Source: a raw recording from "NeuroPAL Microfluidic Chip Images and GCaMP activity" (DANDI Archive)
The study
The authors image calcium across the head neurons of young adult C. elegans given two odours and a salt. The NeuroPAL colour code lets neurons be identified in a separate still image, not shown here.

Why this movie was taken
It is one of many such recordings, not chosen for its content, so it may be uneventful. Worm 20190924_01 (strain OH16230) is semi-immobilized in a microfluidic chip. Nuclear GCaMP6s is in all neurons: round spots are nuclei, brighter when calcium rises. Fine specks behind the brain are probably autofluorescent gut granules. One grey panel: spinning-disk maximum projection of 21 planes 1.5 µm apart, so nuclei at different depths can overlap. Taken at 4 volumes/s, 3 averaged per frame (about 0.75 s); 240 frames, 0 to 179.2 s, an excerpt of a longer recording. Pixels 0.267 µm; fixed contrast, gamma 0.7; orientation may be rotated or mirrored; motion and bleaching not corrected. Pulses: 2,3-pentanedione 19.8 to 29.8 s; 2-butanone 79.8 to 89.8 s; 160 mM NaCl 139.8 to 149.8 s.

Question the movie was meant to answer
Does the activity of head neurons change around each chemical pulse, and if so in which nuclei, when and in what direction?

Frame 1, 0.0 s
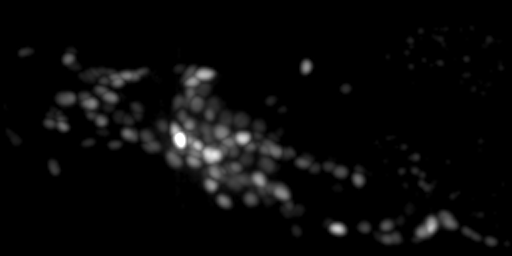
This is the head nervous system of a young adult worm, with GCaMP6s in each neuron's nucleus reporting calcium there, a slightly delayed and smoothed proxy for electrical activity. The snout probably lies to the left, where the looser anterior ganglion sits. The crowded middle probably holds the lateral and ventral ganglia around the nerve ring, whose neurites are unlabelled. The string of nuclei along the lower edge, running back toward the gut granules, fits the retrovesicular ganglion and the start of the ventral nerve cord, making that side ventral.

From other work, ciliated amphid neurons such as AWA, AWC and ASE detect odours and salt at the nose tip. Some are excited when a chemical arrives, while others are inhibited and fire on its removal. They drive interneurons, then command and motor neurons that set forward or backward movement. Three pulses will test this pathway, beginning at 19.8 s.

No stimulus has arrived, so this is baseline. One nucleus at the front of the central cluster is saturated, a few near it and in the ventral chain are bright, and most are dim. High resting calcium could explain the bright ones, but so could stronger reporter expression or overlap in depth; only changes over time can separate these.

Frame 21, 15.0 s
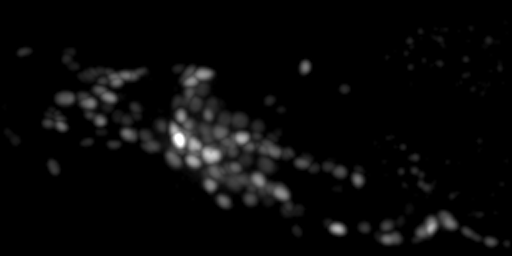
Individual neurons are changing their calcium on their own, before any chemical has arrived, so the network has spontaneous activity. The clearest change is a fall: a nucleus at the front dorsal edge of the anterior ganglion starts bright, halves within about 5 s and stays dim, as expected when a calcium transient that began before the excerpt decays. Its neighbours hold steady, which argues against bleaching or head movement. A few other nuclei, including the bright one near the front of the ventral chain, dim more slowly by about a fifth, and slow bleaching could contribute there.

Other neurons rise at different times. One just behind and ventral to the saturated nucleus brightens by about 5 s, then fluctuates; another, dorsal to the saturated nucleus, rises from about 13 s. One lower retrovesicular nucleus brightens gradually, while the one behind the bright front nucleus of that chain pulses briefly near 4.5 and 11 s. A mid-cluster nucleus slowly dims. From other work, immobilized worms keep cycling through motor-command states (PMC6624016), so some of this could be internal drive, but identities are unknown here.

The saturated nucleus and most other bright ones stay bright, which fits strong expression or sustained calcium. Responses to the first odour must be judged against this moving baseline.

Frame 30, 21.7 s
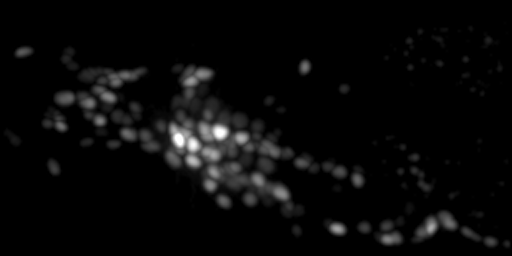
The first odour, 2,3-pentanedione, has been on for about two seconds, and a small set of neurons changes calcium sharply. Between 19.5 and 21.0 s a dim mid-cluster nucleus jumps almost to saturation, its anterior neighbour brightens, and the nucleus just behind the saturated one climbs through 21.7 s. Over the same step calcium falls in a bright nucleus ventral to them, by about a third, and halves in a dim nucleus between the dorsal group and the front of the cluster. A nucleus near the snout, on the dorsal side, starts to brighten too, while the retrovesicular chain barely changes. Neighbours hold position, so movement does not explain these opposite changes.

The timing fits odour-evoked activity: probably some sensory neurons excited, others suppressed, with interneurons recruited within a volume or two. In other work AWA is excited and AWC suppressed by the related diketone diacetyl (PMC6894930), and 2,3-pentanedione is sensed by the AWC-OFF cell (PMC4714817), so an odour-suppressed cell like the bright ventral one could be AWC; nothing here identifies it. A spontaneous network switch remains possible after one pulse.

The nucleus dorsal to the saturated one, raised at 15 s, began fading by about 17 s, before the odour, so that transient was spontaneous.

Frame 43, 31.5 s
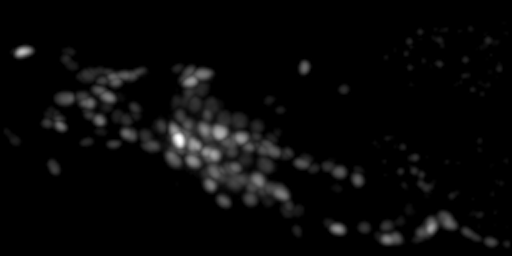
The odour-activated neurons held their calcium high for nearly the whole pulse, then dropped together just after the odour ended at 29.8 s. The mid-cluster nucleus stays near saturation through 30.0 s; by 31.5 s it has fallen to moderate brightness, along with its anterior neighbour and the nucleus behind the saturated one. The dim dorsal nucleus that the odour suppressed stays low through the pulse and begins to recover. This match to both onset and offset makes an odour response more likely than a spontaneous switch, though one pulse cannot exclude coincidence. Sustained sensory drive, perhaps relayed to interneurons, could produce it.

The other suppressed neuron, the bright one ventral to the activated pair, stays dim and has not yet rebounded. The dorsal snout nucleus behaves differently again: it climbs until about 28 s and remains bright after removal, suggesting slower or longer-lasting activation.

Two other changes are not tied to odour removal. A small nucleus just ventral to the dorsal group fires briefly in mid-pulse, peaking near 25.5 s, and is nearly back down by 30 s. A nucleus farther ventral in the central cluster also peaks near 25.5 s and fades from about 27 s. The retrovesicular chain changes little, so this interval shows no clear motor-circuit switch there.

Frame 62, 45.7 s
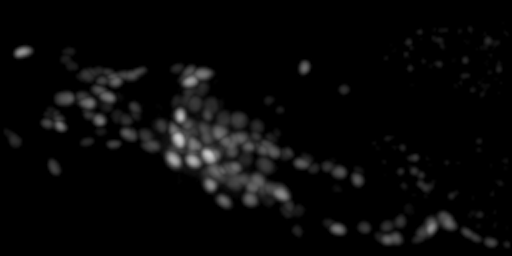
The first odour response has faded, and about 11 to 16 s after odour removal the network moves to a different activity state. The mid-cluster odour-activated nucleus and its anterior neighbour keep dimming until about 37 s, while the dorsal snout nucleus declines only slowly. Meanwhile the ventral nucleus that the odour had suppressed recovers gradually from about 34 s to near its starting brightness. That is late for a direct response to odour removal, so it may be either a slow rebound or network drive. A large, dim dorsal nucleus also brightens between about 31 and 36 s.

The faster switch comes between 41 and 46 s. The nucleus dorsal to the saturated one rises sharply, the two along the ventral front edge brighten one after the other, and one small retrovesicular nucleus begins to rise by 45.7 s. Over the last step the saturated nucleus dims, as do one behind the mid-cluster and one farther ventral. Its fall shows that the saturated nucleus's brightness was partly calcium, not only expression.

The dorsal nucleus appears to be the one that fired at 15 s, before any odour, which favours internal drive. Opposed, staggered changes fit a motor-command switch, as known from other immobilized worms, but a delayed after-effect of odour remains possible.

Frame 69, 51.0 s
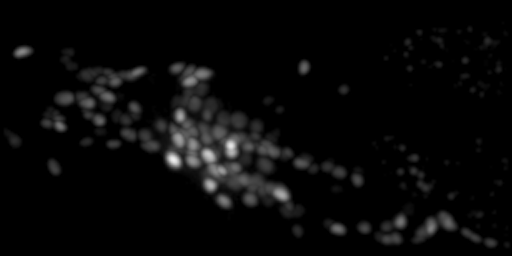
The switch of network state begun around 41 s continues with no chemical present, about 21 s after odour removal, as neurons hand activity over in sequence. The formerly saturated nucleus keeps losing calcium over about 5 s, down to moderate brightness, and the rearmost of the two ventral front-edge nuclei falls too. Its anterior partner instead climbs close to saturation by about 50 s, so their shared activation has split.

The newest recruits are two touching nuclei in the rear of the mid-cluster: both begin rising near 47 s, and the dorsal one accelerates to near saturation by 51.0 s. A small retrovesicular nucleus rises steeply, mainly between 45 and 49 s, while one ventral to it dims. Smaller rises appear in the dorsal group, at the rear dorsal edge of the anterior ganglion and along the ventral edge of the cluster.

Changes reaching the ventral ganglion strengthen the idea of an internal motor-command transition, probably with excitation and inhibition between opposing groups. Slow indicator decay may stretch the falls, and a delayed odour effect cannot be excluded.

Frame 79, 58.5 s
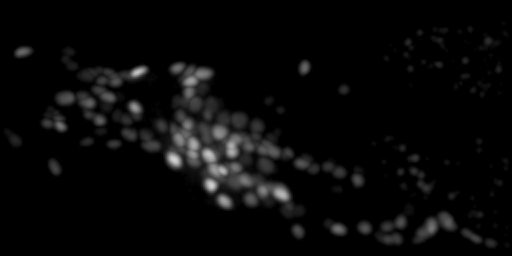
The activity state that began around 41 s is moving into a later phase: the neurons recruited first lose calcium while a slower set keeps gaining it, with no chemical present and more than 20 s still to go before 2-butanone. The touching pair in the rear mid-cluster peaks near 53 to 55 s, then its dorsal member falls first and fastest, so by 58.5 s both are only moderate. The dorsal nucleus at the front of the central cluster, apparently the one that rose at 41 to 46 s, fades from about 55 s and is dim by 58.5 s. The retrovesicular nucleus that rose near 47 s dims over the same seconds.

As these fall, nuclei at the rear of the anterior ganglion brighten, most strongly the one at its dorsal edge, along with one just below the dorsal group, several in the ventral central cluster and the frontmost retrovesicular nucleus. Most of these had begun climbing by about 48 to 50 s. The formerly saturated front nucleus stays at its low level, so the overall state has not reversed. These changes in stationary nuclei probably reflect a handover between early and late members of one motor-command state; without identities, its direction is unknown. The pair's fall may partly reflect slow calcium clearance.

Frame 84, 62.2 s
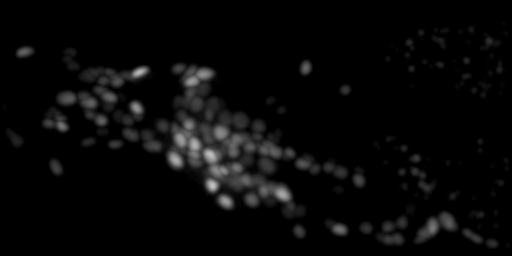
The active state is running down and the first signs of a return appear: several neurons lose calcium over about 4 s, few gain it, and no chemical is present. The touching pair in the rear mid-cluster keeps falling, from moderate to dim by 62.2 s. This smooth tail is probably calcium clearance and slow indicator decay after their drive ended. A small ventral-cluster nucleus and the bright one at the cluster's anterior ventral edge also dim gradually, as does the small retrovesicular nucleus that had risen near 47 s.

The nucleus just below the dorsal group, which had recently brightened, fades mainly between 60.7 and 62.2 s, so its activation was brief. It appears to be the one that fired in the middle of the first odour pulse; brief firing without odour suggests that the earlier transient need not have been odour-driven.

The nucleus at the dorsal rear of the anterior ganglion peaks at about 60.7 s and is still bright at 62.2 s, though already starting to fall. The formerly saturated nucleus at the front of the central cluster rises from about 61.5 s, ending its low period. These unequal changes in stationary nuclei argue against simple bleaching and suggest that the opposing group is beginning to take over.

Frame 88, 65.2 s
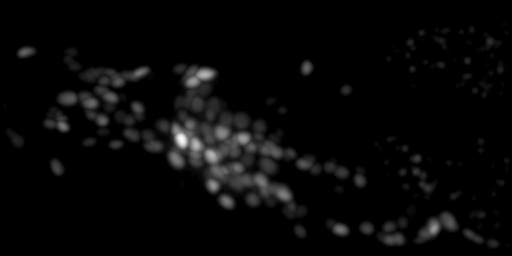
The network is switching again, with no chemical present and about 15 s to go before 2-butanone. At the front of the central cluster, what appears to be the originally saturated neuron regains calcium steadily from 62.2 s and is close to saturation by 65.2 s. Having fallen and recovered, it was probably released from inhibition or re-excited; bleaching could not reverse like this. A mid-cluster neuron joins about a second later, brightening mainly after 63.7 s, and one nucleus in the dorsal group and one in the ventral part of the cluster rise over the same step.

Over the same 3 s, the two bright neurons at the rear of the anterior ganglion lose calcium, as do the anterior ventral front-edge neuron and another farther along that edge. Opposed changes fit competing neuron groups, perhaps a partial return to the earlier motor-command state, though without identities that is a guess. The ventral chain takes part: its bright posterior nucleus gains about a third while the small one that had joined the other state falls back to dim.

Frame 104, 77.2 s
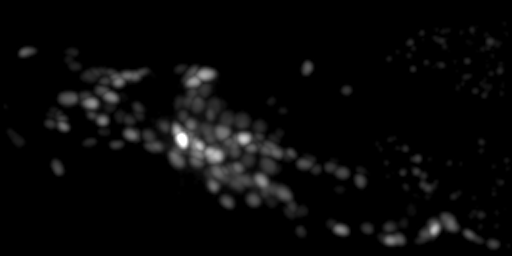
The switch seen at 65.2 s completes and then holds, so the network enters the 2-butanone pulse, less than 3 s away, in a fairly steady state. The front neuron saturates by about 67 s and stays saturated, while the mid-cluster neuron that joined later climbs until about 70 s and remains bright. A neuron touching the back of another bright mid-cluster cell is recruited more slowly, between about 69 and 75 s, and one at the ventral rear of the anterior ganglion rises slowly from about 70 s.

The opposing group keeps losing calcium: the two rear anterior-ganglion neurons dim, one mostly by 69 s, and the ventral front-edge pair fades gradually. In the ventral chain, one lower retrovesicular nucleus and the bright posterior nucleus brighten as the frontmost one fades. This supports a sustained motor-command state involving ventral neurons, though its direction is unknown. Another retrovesicular nucleus follows neither group: it keeps pulsing every 5 to 6 s, as it has since the start, so it carries a separate, faster rhythm. Already saturated neurons cannot reveal further increases when the odour arrives.

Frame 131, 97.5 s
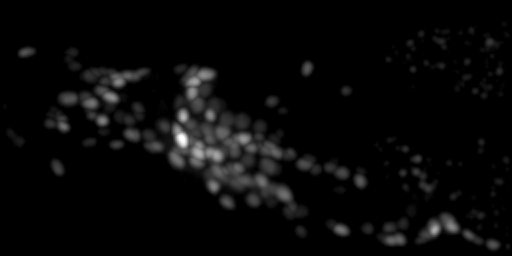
The second odour, 2-butanone, excites a small mid-cluster group that tracks the pulse. One neuron jumps by 81.0 s, stays bright until odour removal, has partly fallen by 90.7 s and is near baseline at 94.5 s. Its anterior neighbour and the neuron just behind the saturated one rise and fall more weakly, while a more ventral neighbour brightens only for the first few seconds. By position, the first three appear to be those activated by the first odour. The dim dorsal cell suppressed by that odour is halved again and recovers after removal. Repetition makes odour-driven input much more likely than coincidence, although these could be sensory cells or their targets. The dorsal snout neuron shows no comparable rise this time, so the two responses overlap only partly.

One neuron shows the opposite pattern. Lying just ventral to the one behind the saturated cell, it loses about a third of its signal during the odour and doubles from about 92 s, within 3 s of removal. That fits a cell suppressed by odour and released by its removal. In other work butanone is sensed by the AWC-ON cell (PMC4714817), making it a candidate only.

Other late changes are harder to assign. The neuron below the dorsal group rises from about 85 s, before removal. The one dorsal to the saturated neuron rises mainly between 92 and 97.5 s, but it appears to have fired spontaneously at 15 s, so another internal switch is plausible. Retrovesicular changes remain small.

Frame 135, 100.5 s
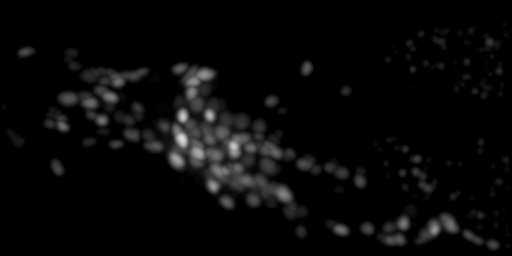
The network is switching state again, about 8 to 11 s after 2-butanone ended, and it appears to be replaying much of the sequence of 41 to 51 s. The front saturated neuron loses calcium steadily, as do a mid-cluster neuron behind it and a neuron farther ventral. The dorsal front neuron keeps brightening, and a ventral front-edge neuron climbs. The touching pair in the rear mid-cluster then ignites from about 99.0 s, its dorsal member rising most. One small retrovesicular nucleus jumps from dim to bright, and one at the front of the dorsal group brightens over the same seconds.

By position, many of the same cells rise and fall as before. That recurrence supports a stereotyped command state, with opposing neuron groups probably inhibiting one another and ventral motor circuitry joining in. The replay is not exact: a neuron about 7 µm behind the dorsal front one brightens strongly now but stayed dim in the first switch. The recurrence makes the dorsal front neuron's late 2-butanone rise look like internal switching. It does not explain the odour-suppressed neuron behind the saturated cell, which took little part in the first switch and is already high, so a response to odour removal remains likely there. Both episodes followed odour removal, so odour may still bias the timing; which movement command this represents is unknown.

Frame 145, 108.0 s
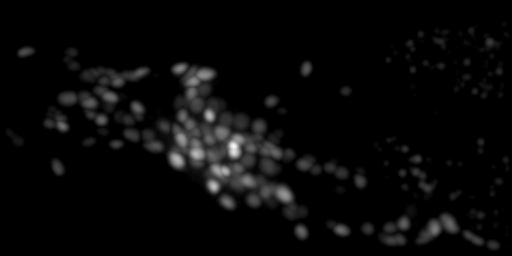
The replayed sequence has moved into its later phase, with no chemical present and more than 30 s to go before salt. The touching pair in the rear mid-cluster reaches full activation: its dorsal member saturates by about 102.7 s, its ventral partner peaks by about 105 s, and both are still very bright at 108.0 s. The originally saturated front neuron keeps losing calcium, steeply until about 104 s and more slowly after that.

The dorsal front neuron then drops out, fading from about 106 s and falling to less than half its peak by 108.0 s, while the neuron 7 µm behind it stays bright. As it falls, a neuron at the rear of the anterior ganglion and the frontmost retrovesicular neuron brighten, apparently the same cells recruited near 58.5 s. This recurrence strengthens the case for a stereotyped internal program, probably with one neuron group handing activity to another. The replay is not exact: last time the pair and the dorsal neuron dropped together between 55 and 58 s, whereas now the pair outlasts it, so the groups are only loosely coupled. The neuron below the dorsal group falls sharply from 99 to 104 s and partly recovers.

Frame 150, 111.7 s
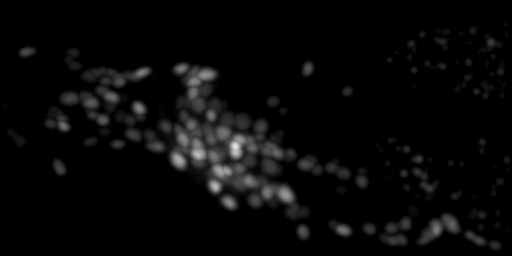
The replay continues to hand activity over: several recruited neurons lose calcium over about 4 s while others gain it, with no chemical present and salt still 28 s away. The neuron about 7 µm behind the dorsal front one fades steadily from bright at 108.0 s to less than half that by 111.7 s, while a more isolated neuron behind the dorsal group dims in parallel. The small retrovesicular neuron that ignited near 98 s also dims, as it did in the same phase near 58.5 s. The touching pair begins to fall, its ventral member more clearly, but both stay bright, so this activation is outlasting the first one. Last time the dorsal member led the fall, so even these neighbours are not rigidly coupled.

Against this decline, a neuron in the ventral rear of the central cluster doubles its brightness, and neurons at the rear of the anterior ganglion climb. The whole head shifts slightly, but neighbouring nuclei keep their brightness, so these are probably calcium changes. With the originally saturated front neuron still sinking, they fit a handover within one network state, with the falls perhaps stretched by slow indicator decay.

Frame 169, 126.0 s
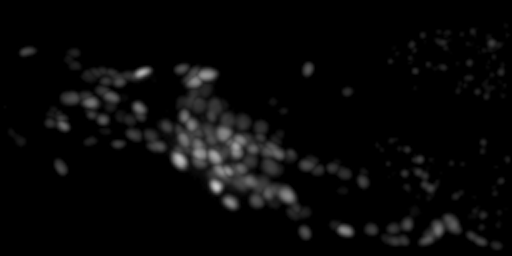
The active state that began around 97 s persists, now with a second wave in some of its members and no chemical present. The originally saturated front neuron does not recover: it sinks slowly to its lowest level of the recording so far by about 125 s, and the mid-cluster neuron that recovered with it near 65 s stays dim too. Meanwhile the dorsal front neuron fires again from about 115 s and stays bright until about 124 s, and the small retrovesicular neuron that ignited near 98 s rises again by about 118 s. The two ventral front-edge neurons climb to about 120 s, and the neuron at the rear dorsal edge of the anterior ganglion brightens throughout.

The touching rear mid-cluster pair loses calcium until about 120 s, then both members rebound near 124 s, the dorsal one most, before dropping by 126.0 s. Renewed drive, not only slow clearance, must shape this. The dorsal front neuron starts to fade in the same 2 s, so the state may be near its end. The neuron below the dorsal group fades mainly between 115 and 119 s, and the isolated one behind it also dims.

This episode has lasted nearly 30 s, longer than the first, and includes a repeat ignition, so the program is recurrent but not fixed in length. One bright mid-cluster neuron climbs steadily against the front neuron's trend, so it follows neither group simply.

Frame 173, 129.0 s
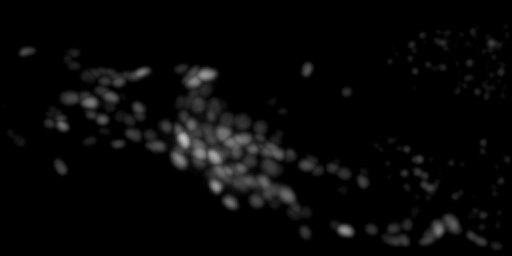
The long active state now ends in a rapid switch, about 11 s before salt. By position, the originally saturated front neuron, at its lowest at 126 s, doubles its signal by 129.0 s and is bright but not yet saturated. Over the same 3 s, the anterior ventral front-edge neuron falls from very bright to moderate, while its partner farther along that edge and the dorsal rear anterior-ganglion neuron also lose calcium. The dorsal front neuron fades mainly by 127.5 s, and the touching rear mid-cluster pair continues to decline, with a neighbour just dorsal to it brightening late.

These opposed changes closely repeat those near 65 s, in much the same cells. That recurrence strengthens the case for two competing command states, probably through mutual inhibition, with slow calcium clearance stretching the falls. With no chemical present, internal drive is likely. The bright nucleus near the front of the ventral chain holds steady, but two smaller ones that had joined the active state, the frontmost and one farther back, lose roughly half their signal. That pattern also repeats the earlier return, so ventral circuitry probably takes part.

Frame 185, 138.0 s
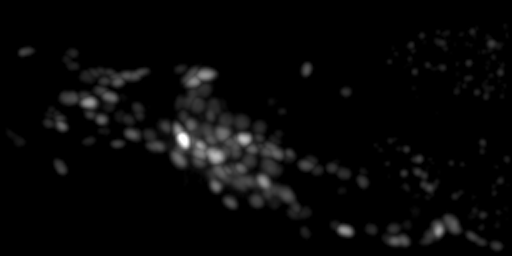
The switch begun at about 126 s completes and then holds, so the network meets the salt pulse, under 2 s away, in much the same state it was in before 2-butanone. The originally saturated front neuron reaches saturation by about 132 s and stays there, while a mid-cluster neuron farther back climbs quickly to 132 s, then plateaus. A neuron touching the back of another bright mid-cluster cell joins later, mainly between 133.5 and 136.5 s, and one in the ventral rear of the cluster brightens by 132 s. The opposing group keeps dimming: the ventral front-edge pair and two rear anterior-ganglion neurons.

This order, front cell first and touching neighbour last, repeats 62 to 71 s, which supports a stereotyped, self-sustaining command state. A lower retrovesicular nucleus again brightens modestly as one at the front of that chain fades, so ventral motor circuitry probably takes part. Salt-evoked increases in the saturated front neuron would be hidden.

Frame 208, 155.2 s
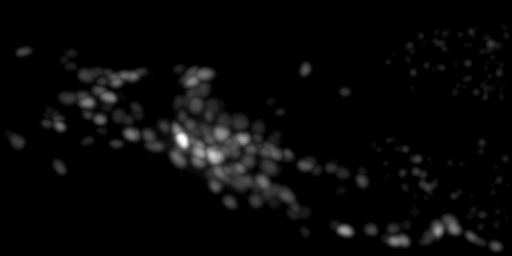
The 160 mM salt pulse draws opposite, time-locked responses from two nearby mid-cluster neurons. One, touching the front of a bright cell, jumps between 140 and 142 s to nearly three times its baseline, fades slightly by 149.2 s and is near baseline by 152.2 s, after salt ends at 149.8 s. Its dorsal neighbour dims within about 2 s, stays low, then rebounds by 152.2 s and exceeds its starting brightness by 155.2 s. This fits an ON/OFF pair. In other work ASEL responds to a salt rise and ASER to a fall (PMC6333676), so these are candidates, though one pulse cannot identify them. By position the dorsal neighbour is also the nucleus that both odours excited, so it may be one cell with opposite responses or two cells overlapping in depth.

A second neuron shares the suppression and rebound: the one just ventral to the cell behind the saturated neuron nearly halves during salt and more than doubles by 152.2 s. It dimmed and rebounded with 2-butanone too, which supports a true response to removal. After removal a small neuron ahead of the saturated one also brightens.

At the snout, a ventral nucleus rises between about 145 and 152 s and stays raised. It is not the dorsal snout cell that pentanedione activated, which rises only slightly.

The saturated neuron holds throughout, so salt did not visibly break the command state. By 155.2 s, however, a bright anterior-ganglion neuron has dimmed and a retrovesicular one has risen modestly.

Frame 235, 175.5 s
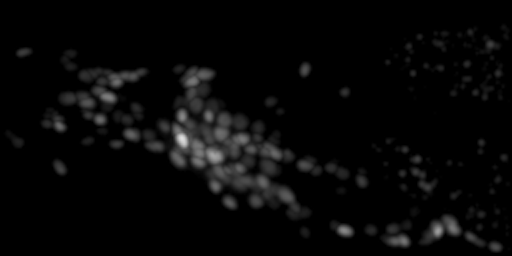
The salt responses fade gradually, and near the end the network begins to shift, over 20 s after salt was removed. The suppressed neuron just ventral to the one behind the saturated cell loses its post-salt rise slowly, to below its pre-salt level by about 169 s, and the odour-excited mid-cluster nucleus stays raised until about 160 s, then declines. The ventral snout neuron fades over about 15 s. The neuron directly behind the saturated one did not take part in the salt response but brightens modestly between about 157 and 163 s. Slow decay suggests prolonged drive after removal or slow calcium clearance.

The saturated front neuron comes off its ceiling at about 158 s and loses about a fifth of its signal by 175.5 s, with its mid-cluster partner also declining; the command state seems to be weakening, though bleaching may add to this. The neuron below the dorsal group rises from about 157 s, dips near 172 s and rises again. Another, 7 µm behind the dorsal front neuron, climbs gradually from about 162 s. The dorsal front neuron then brightens sharply between 170 and 174 s, with the isolated neuron behind the dorsal group. By position, this resembles the start of the earlier replays. The varying delay after each pulse favours internal timing over a fixed OFF response, but the handover is incomplete. In the ventral chain, one nucleus only continues its regular pulses and a lower one dims, while the nucleus that ignited in both earlier switches stays dark.

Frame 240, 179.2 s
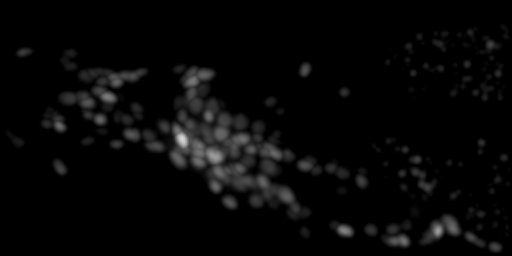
The handover that seemed to be starting at 175.5 s does not go through before the excerpt ends. The dorsal front neuron begins losing calcium by about 176 s, falls fastest between 176 and 178 s, and is dim by 179.2 s. Meanwhile the originally saturated front neuron stays bright, weakening only slightly, and the touching rear mid-cluster pair does not ignite. Neighbouring nuclei hold position, so the fall is a real calcium change.

My comparison with the start of the replays is therefore weakened: this looks more like the brief spontaneous transient of the same neuron near 13 to 18 s, before any chemical. Its firing alone probably cannot flip the command state; other neurons may have to join, or the opposing group may have to be released from inhibition. The retrovesicular nucleus that ignited in both full switches stays dark. Another retrovesicular nucleus brightens for about 2 s and one at the ventral edge of the cluster dims, but each has pulsed every 5 to 6 s throughout, so these are beats of an ongoing rhythm and not signs of a switch. The recording stops too early to show whether a later switch follows.

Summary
Chemosensory neurons report odours and salt to interneurons and motor circuits, and nuclear GCaMP6s shows this as slow calcium changes. Here, brief chemical responses rode on a strong internal rhythm. 2,3-pentanedione raised calcium in a few mid-cluster neurons from about 20 s until just after removal, and lowered it in two others. 2-butanone, by 81 s, activated apparently overlapping cells, which fell only after the odour ended. Salt, by 142 s, excited one mid-cluster neuron and suppressed two neighbours, which rebounded after removal.

Independently, the network alternated between two states. In one, the front neuron is near saturation (0, 77.2 and 138.0 s). In the other it is weaker, while ventral front-edge neurons, the touching mid-cluster pair and some ventral-chain neurons are brighter (51.0 and 108.0 s). Switches near 41 to 51 s and 97 to 105 s, with returns near 62 to 69 s and 126 to 132 s, probably reflect mutually inhibiting motor-command groups. The second active episode was longer and included a repeat ignition near 115 to 124 s. Slow indicator decay stretches the falls.

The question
Yes in part: head neurons change at every pulse. For pentanedione, 19.5 to 31.5 s shows mid-cluster increases that end with the odour, and decreases in a bright ventral neuron and a dim dorsal one; a dorsal snout neuron rises slowly and outlasts it. For butanone, 81.0 to 94.5 s shows a similar, smaller increase, the same dorsal decrease, and a third neuron, just ventral to the cell behind the saturated one, that dims and rebounds. For salt, 140.2 to 155.2 s shows one increase, decreases with rebound in that third neuron and in the odour-excited mid-cluster nucleus, and a late rise in a different, ventral snout cell. Most other changes, such as those after 41 s and 97 s, cannot be separated from spontaneous switching. Each chemical came once, nuclei overlap, the front cell saturates, and the neurons cannot be named without the NeuroPAL image.

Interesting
1. Ventral-chain neurons follow the two states: one small retrovesicular nucleus lights only when the front neuron is low, while a bright posterior one and a lower one are brighter when it is high. They could belong to opposing backward and forward circuits. I am confident in the alternation, less in its meaning. Tests: name the cells with NeuroPAL and compare with moving worms.

2. One neuron is suppressed by butanone and salt and rebounds after each, and another is suppressed mainly by pentanedione. In other work AWC-ON senses butanone and AWC-OFF pentanedione (PMC4714817), so the two could be that pair, although the second recovers late. A neuron in another worm of this dataset also dims with butanone and salt and rebounds, though it dims with pentanedione too. Confidence is moderate in the responses, low in identity. Tests: repeated, shuffled pulses, buffer-only switches and NeuroPAL names.

3. The dorsal front neuron rises at the start of both full switches, but its brief activations near 15 s and 174 s produced no full switch. It may bias the network without being sufficient. Confidence is moderate for the pattern, low for cause, as it is tracked only by position. Test: optogenetic activation or silencing in each state.

4. One retrovesicular nucleus, and less regularly one at the ventral edge of the cluster, pulses every 5 to 6 s through both states and all three chemicals. They are not in step with each other, and may carry a local motor or other rhythm independent of the slow command states. Confidence is high in the pulsing, low in its role. Test: longer recordings with identified cells.

